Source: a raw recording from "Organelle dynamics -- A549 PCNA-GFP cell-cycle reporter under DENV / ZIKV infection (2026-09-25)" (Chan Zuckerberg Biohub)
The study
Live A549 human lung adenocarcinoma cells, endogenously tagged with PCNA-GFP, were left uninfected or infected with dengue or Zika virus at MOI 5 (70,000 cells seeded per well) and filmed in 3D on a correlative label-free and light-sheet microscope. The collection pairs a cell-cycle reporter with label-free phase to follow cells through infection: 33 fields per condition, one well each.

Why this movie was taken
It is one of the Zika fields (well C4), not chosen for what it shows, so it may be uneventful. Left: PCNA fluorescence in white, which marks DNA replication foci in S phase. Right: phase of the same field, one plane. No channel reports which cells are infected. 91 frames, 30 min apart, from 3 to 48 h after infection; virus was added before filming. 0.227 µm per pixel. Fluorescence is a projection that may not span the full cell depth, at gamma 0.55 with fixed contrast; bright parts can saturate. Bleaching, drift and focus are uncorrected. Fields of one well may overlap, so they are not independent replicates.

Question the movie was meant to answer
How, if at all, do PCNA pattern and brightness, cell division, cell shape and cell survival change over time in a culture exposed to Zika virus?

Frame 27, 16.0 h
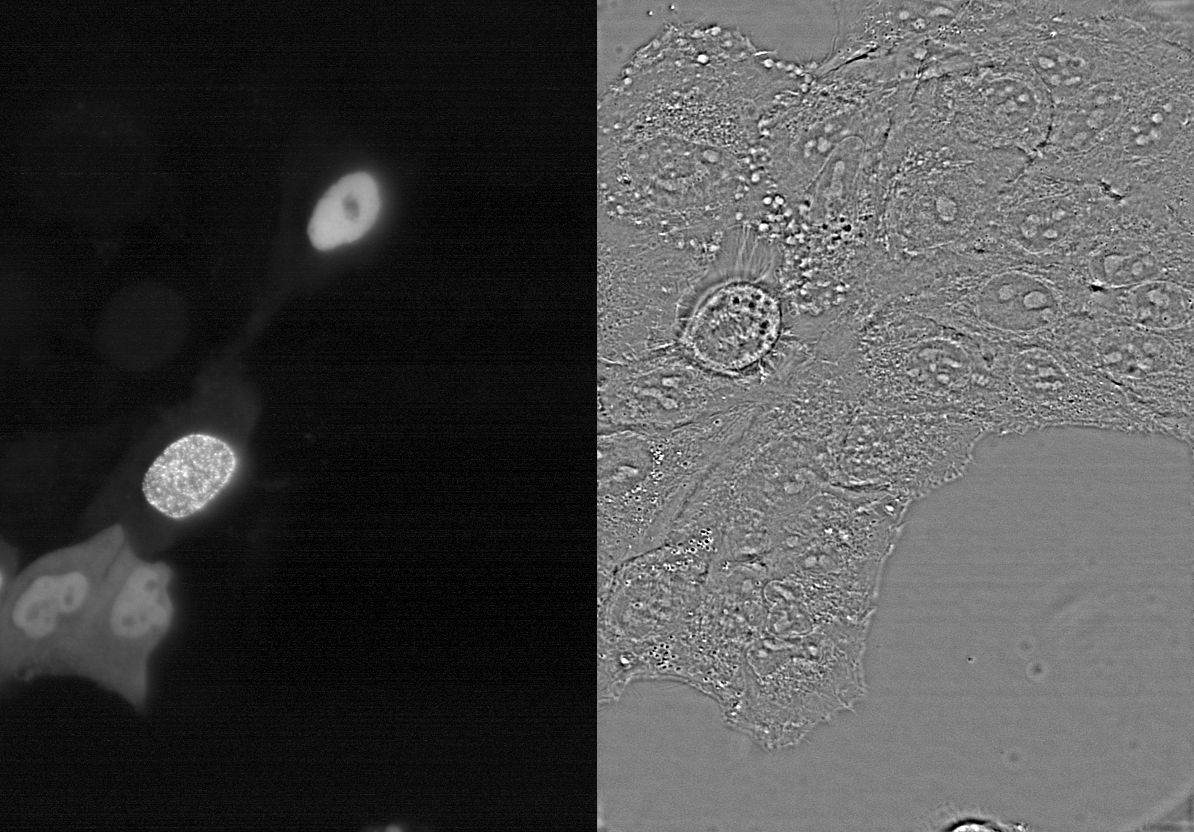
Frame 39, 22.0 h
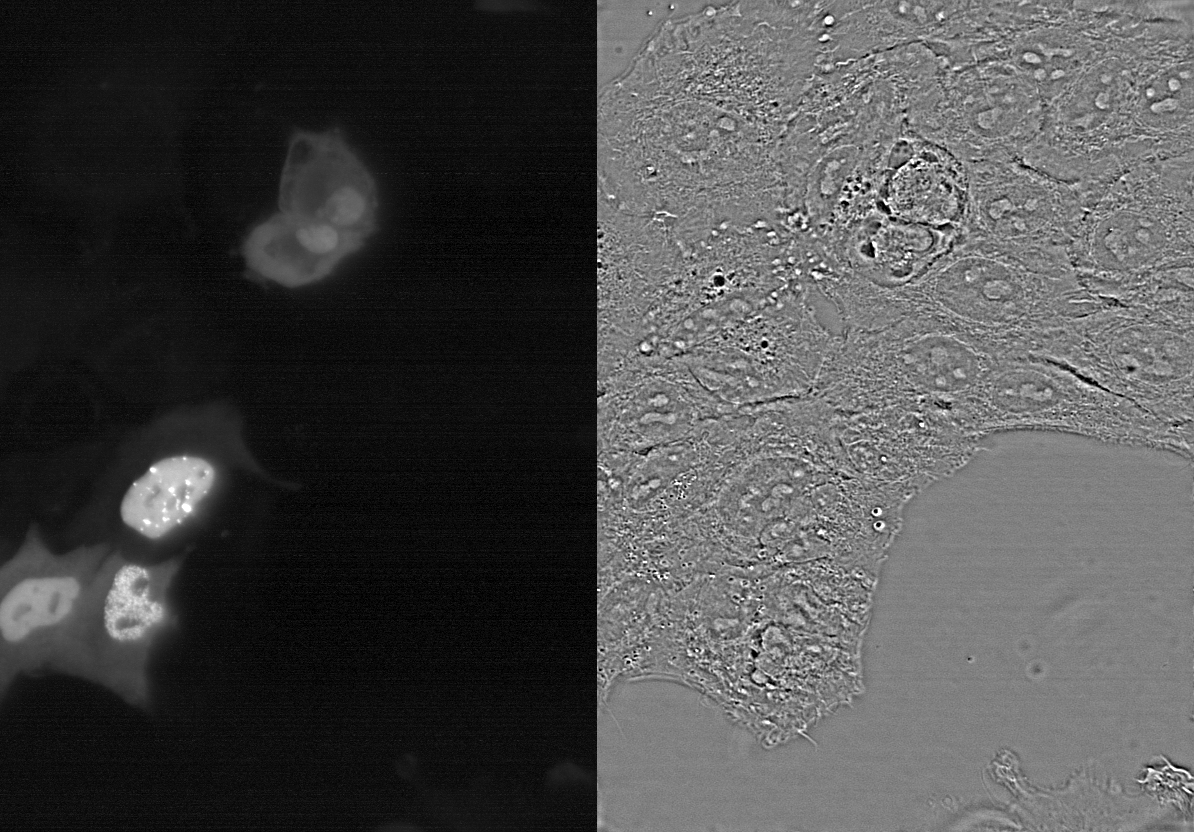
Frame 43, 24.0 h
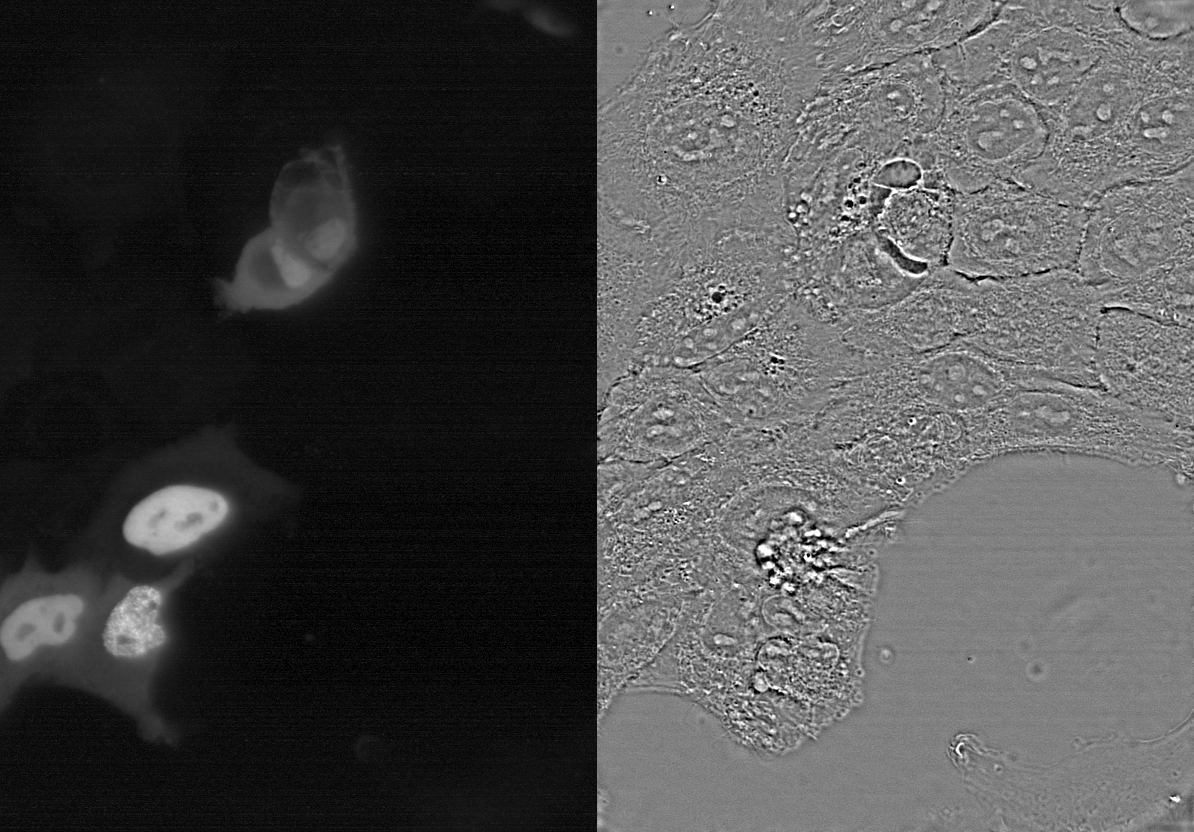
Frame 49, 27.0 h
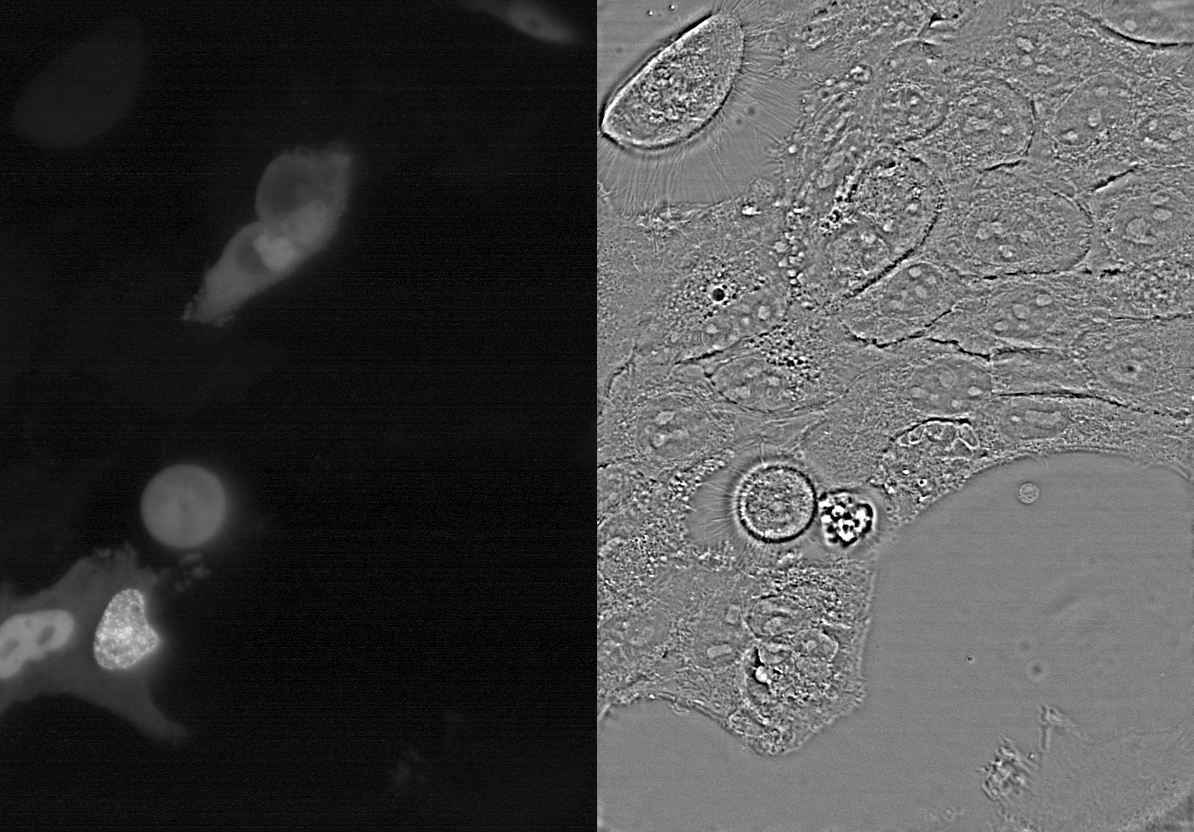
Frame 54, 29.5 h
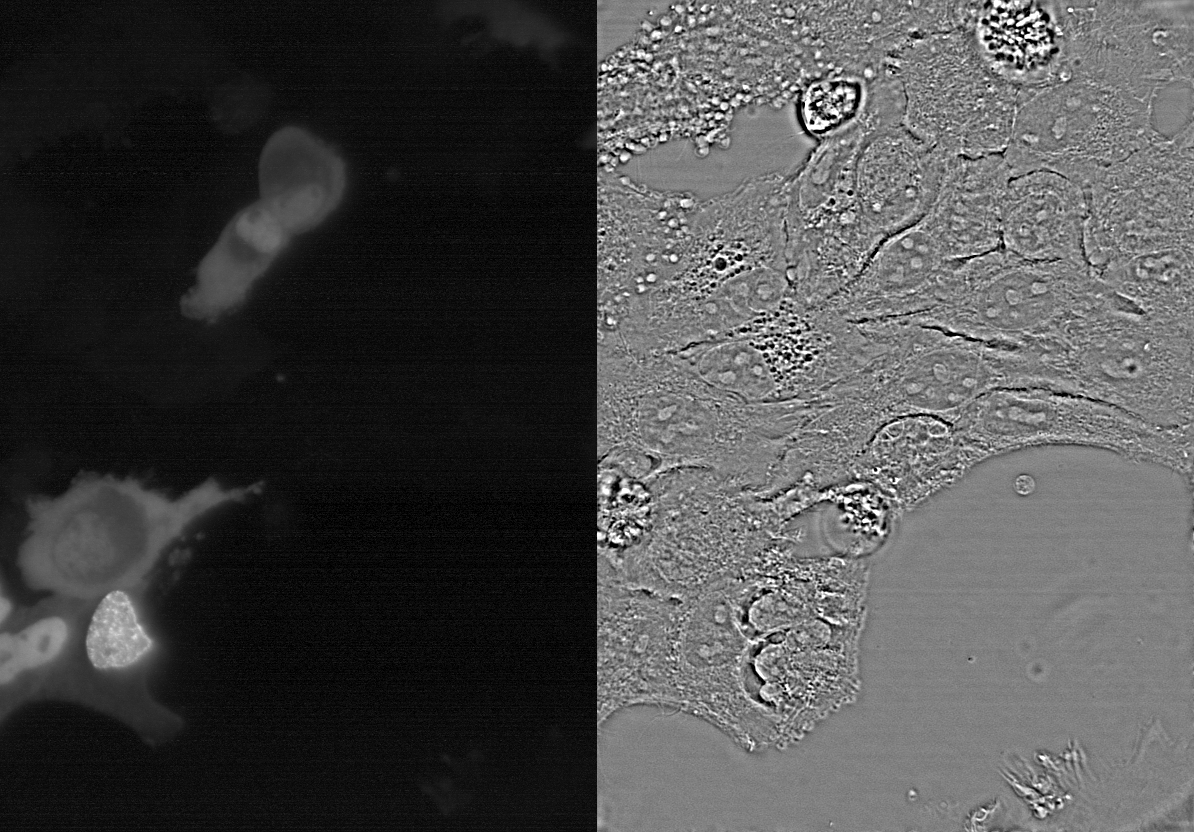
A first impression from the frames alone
Nuclear recovery of PCNA after mitosis looks weaker in each later division. Seen: after the 13.5 h division the two nuclei stand clearly above a PCNA-rich cytoplasm. After the 19 h division each daughter has only a small nucleus modestly brighter than its cytoplasm for over 10 h. After the 28 h exit the single nucleus-like area is no brighter, or barely brighter, than the outer cytoplasm until the cell collapses. Before these divisions the same lineages had very high nuclear-to-cytoplasmic contrast. Established knowledge: re-formed nuclei re-import PCNA, and G1 cells can hold some in the cytoplasm; flaviviruses have been reported to disturb nuclear pore components. Inference: import, pore assembly or nuclear growth may fail progressively. Cell thickness in the projection could distort the ratio.

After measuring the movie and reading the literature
Weak nuclear PCNA after division: virus cause unproven
In one Zika field three cells dividing at different times regained less and less nuclear PCNA relative to cytoplasm, but the trend is reversed in another Zika field and one crowded uninfected cell group also shows weak contrast, so a progressive virus-caused import failure is not supported, though not excluded.

First, what could not be tested: cell thickness, infection of each cell, the identity of the dim body and the import rate itself. All need the 3D stacks or stains. The pictures are projections of unknown depth, and projection alone can lower the apparent ratio by laying cytoplasm over a small nucleus.

When a cell enters mitosis its nuclear envelope opens and PCNA floods the cytoplasm; the daughters then gather it back. The first reader saw this weaken over three events in one Zika field, and the measurement agrees. Near 2.5 h after division, nuclear-to-cytoplasmic PCNA was 2.0-2.7 in the two edge daughters, 1.5 in the lower daughter of the uppermost cell and 1.4 in the middle cell. The edge pair rose to 3.1-3.5 by 5 h; the others did not.

The mechanism is not supported. These are three lineages, one event each. Across fields, 5 of 10 Zika cells lay below 2 near this age (main 3 of 5, 0301 2 of 2, 0108 0 of 3), against 2 of 5 uninfected readings, both from one crowded cluster with lobed nuclei. In 0108 the order is reversed: 2.5-2.6 after the 23.5 h division, about 11 after that at 37 h, whose cytoplasm is so dim that the exact ratio is unstable; its daughters show replication foci by 47.5 h. So neither a general decline with time nor restriction to infected wells holds.

Evidence also points the other way. Patch ratios below 1.5 came only from Zika cells, the middle cell stayed low after spreading, and my control counter-example is a single lineage. A whole-cell contrast metric failed to separate the edge cell from the middle cell. An effect of infection is therefore not excluded. The middle cell is a poor witness: it was round for at least 2 h, seems not to have divided in two and collapsed 6.5 h later.

The closer look changed what the late cells contain. In 3 of 3 late cells of this movie, the apparent dim nucleus is a small indented nucleus beside a larger body at mostly 0.5-0.7 of cytoplasmic signal, granular in phase. Similar bodies appear by eye in 0301 and 0108. They resemble the one-sided Zika replication compartments known from A549 and live ER imaging, but no stain proves this, and the uninfected cluster has dim patches that I did not measure.

Nucleoporin loss in Zika-infected Huh-7 cells is published. The dataset has no paper. What remains new is small: a live PCNA view of such a body beside nuclei re-forming after division. I score it low.

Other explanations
1. Progressive import or pore failure (about 15%). For: order 2-2.7, 1.5, 1.4 at +2.5 h in main; 0301 also low; the lowest ratios are in Zika cells; nucleoporin loss in Zika-infected Huh-7 (PMC7354628). Against: three lineages with one event each; opposite order in 0108; 2 of 5 control readings also below 2. A crescent-nucleus cell in 0301 keeps bright nuclear PCNA for about 20 h (by eye, not measured), but it had not recently divided, so it tests retention and not post-mitotic import.
2. Cell-specific post-mitotic damage, slow nuclear growth or leaky envelope (about 20%). For: the middle cell stays round at least 2 h, seems to exit without two daughters, and collapses 6.5 h later; the uppermost cell's daughters start to collapse from 34.5 h. Against: no envelope marker; ratios low for hours before death.
3. Bleaching, gamma or contrast alone (under 5%): ratios are within a frame and gamma was undone. Projection is different: it can produce the effect and belongs to the best explanation.
The rest is unexplained.

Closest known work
Nearest: PMC10754076 (opened in passages): live ER imaging; Zika perinuclear main replication compartments of 50-300 square micrometres, rising from 16 hpi. Same: position and timing. Differs: ER marker, HeLa in the time-lapse, no PCNA or division in the passages read.
PMC13288479 (opened in passages): Zika replication vesicles cluster on one side of the nucleus in A549. Differs: antibody stains.
PMC13517270 (opened in passages): toroidal Zika compartment beside the nucleus; other cells.
PMC7354628 (opened in passages): TPR, Nup153, Nup98 reduced at 24 hpi in Huh-7; introduction cites kidney-shaped nuclei. No post-mitotic PCNA import in the passages read.
PMC5464964 (opened in passages): endogenous PCNA moves to cytoplasm at envelope breakdown; nuclear level low for 8-10 h after mitosis; uninfected.
PMC5180086, PMC5303270 (not opened; search results): Zika mitotic, centriolar and spindle defects.
Left as new: only the live PCNA view of a dim body beside nuclei re-forming after division in a Zika culture, with its identity unproven.

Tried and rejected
A culture-wide decline with time: contradicted by 0108. Calling low contrast Zika-only: contradicted by 0350, with the limit that this is one cluster. Calling it proven non-viral: also rejected, since the lowest ratios are in Zika cells and infection is not reported per cell. Treating the dim-plus-bright area as one nucleus: rejected, nucleolar holes lie in the brighter part. Whole-cell contrast metric P95/P35: 0350 cluster 1.3-1.7, main middle 1.4-1.6, main upper 2.1-2.2, 0274 3.4, but edge cell only 1.55, so it fails to reproduce the main-movie order and is not relied on. Hand-placed patches, few cells, no statistics.

